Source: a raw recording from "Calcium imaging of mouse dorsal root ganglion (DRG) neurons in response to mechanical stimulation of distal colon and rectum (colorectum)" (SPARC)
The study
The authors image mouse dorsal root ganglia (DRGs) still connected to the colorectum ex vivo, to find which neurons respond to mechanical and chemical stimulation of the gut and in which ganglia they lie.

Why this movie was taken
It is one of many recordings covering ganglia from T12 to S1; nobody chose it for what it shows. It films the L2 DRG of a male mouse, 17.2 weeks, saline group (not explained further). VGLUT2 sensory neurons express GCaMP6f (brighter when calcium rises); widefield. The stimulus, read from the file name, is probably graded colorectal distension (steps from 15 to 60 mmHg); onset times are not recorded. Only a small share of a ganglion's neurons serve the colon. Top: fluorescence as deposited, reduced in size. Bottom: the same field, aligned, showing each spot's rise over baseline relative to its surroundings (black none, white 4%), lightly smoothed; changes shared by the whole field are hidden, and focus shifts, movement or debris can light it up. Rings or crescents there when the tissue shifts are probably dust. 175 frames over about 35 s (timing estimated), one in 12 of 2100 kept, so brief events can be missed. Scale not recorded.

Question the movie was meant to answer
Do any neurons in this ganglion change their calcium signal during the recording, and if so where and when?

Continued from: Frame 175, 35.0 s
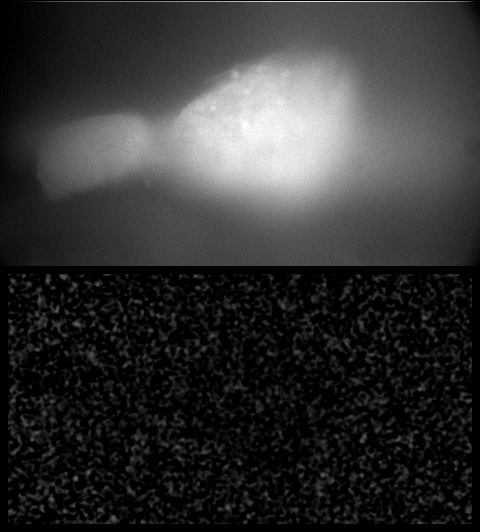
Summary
A stretched colon should depolarise sensory endings through mechanically gated channels. Spikes invading the somata in the dorsal root ganglion would then open calcium channels, and GCaMP6f would report a fast, compact rise with a slower decay. Few L2 neurons are likely to serve the colon: tracing in male mice found distal-colon neurons mostly in L6, with fewer in S1, L5 and T10–L1 (PMC11263295).

The in-focus neurons visibly showed only silence from 0 to 35 s. Superficial somata along the upper margin and in the crowded centre kept their resting glow to within about 1% and their sharpness throughout, and none built a lasting rise.

The tissue, in contrast, moved in a repeated pattern: abruptly at 4.4, 10.9, 17.5 and 24.1 s, and in between at 9.5, 15.7, 22.5 and 29.2 s. A second recording of this ganglion under the same stimulus moves at nearly the same times. The pattern fits four steps of about 5 s, as used in a closely related preparation (PMC6513768). Local signals followed tissue edges: the stump near the neck (4.4–5.0 s), the upper margin (13.3, 21.1, 23.5 s) and a wisp below the neck (repeatedly from 4.4 s, strongest at 32.0 s). At 4.4, 19.5 and 32.2 s the wisp's rise had a neighbouring loss, as expected from moving tissue rather than calcium entry.

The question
No in-focus neuron shows a convincing calcium change, so there is no responder to place or time. The movie argues against a sustained train in a superficial soma, both across the probable steps and between them. A soma-sized rise of 2% lasting a second would probably have stood out; a 1% rise would not. A T13 ganglion from the same dataset does show one soma-sized spot that brightens briefly four times, so such events can be seen in this kind of recording. Brightness shared by the whole field varied by about 1% and did so over empty bath too, so it hides no large common response.

Deep cells, small single-spike rises, brief events between kept frames and steady firing counted as baseline could all be missed. The step times are inferred from movement, and the pressures were not recorded, so failure to respond to distension is likely but not proven.

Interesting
1. The ganglion and stump shift with the probable pressure steps. Distension is probably tugging on the attached nerves: a recording of this ganglion during fluid flow along the gut lining shifts at about 4.4 s and again from about 26 s, but lacks the four-step pattern. Gut contraction is a weaker candidate if the bath contained nifedipine, as in the related preparation (PMC6513768). Confidence is fairly high that the movement follows the stimulus and low on which pressure came when. Recording colonic pressure with tissue position would settle both.

2. The wisp below the neck often flickers near those shifts, yet its two strongest flickers (19.5 and 32.0 s) fall outside them, and it also flickers before the first shift in the fluid-flow recording. Bath flow probably sways it as well. Stopping the flow would test this.

3. No spontaneous transient is visible in any superficial soma. This may mean little ongoing firing, as expected of many intact sensory neurons, or poor viability or masking by out-of-focus glow. Confidence is low. High potassium or nerve-trunk stimulation at the end would show whether these cells can respond detectably.

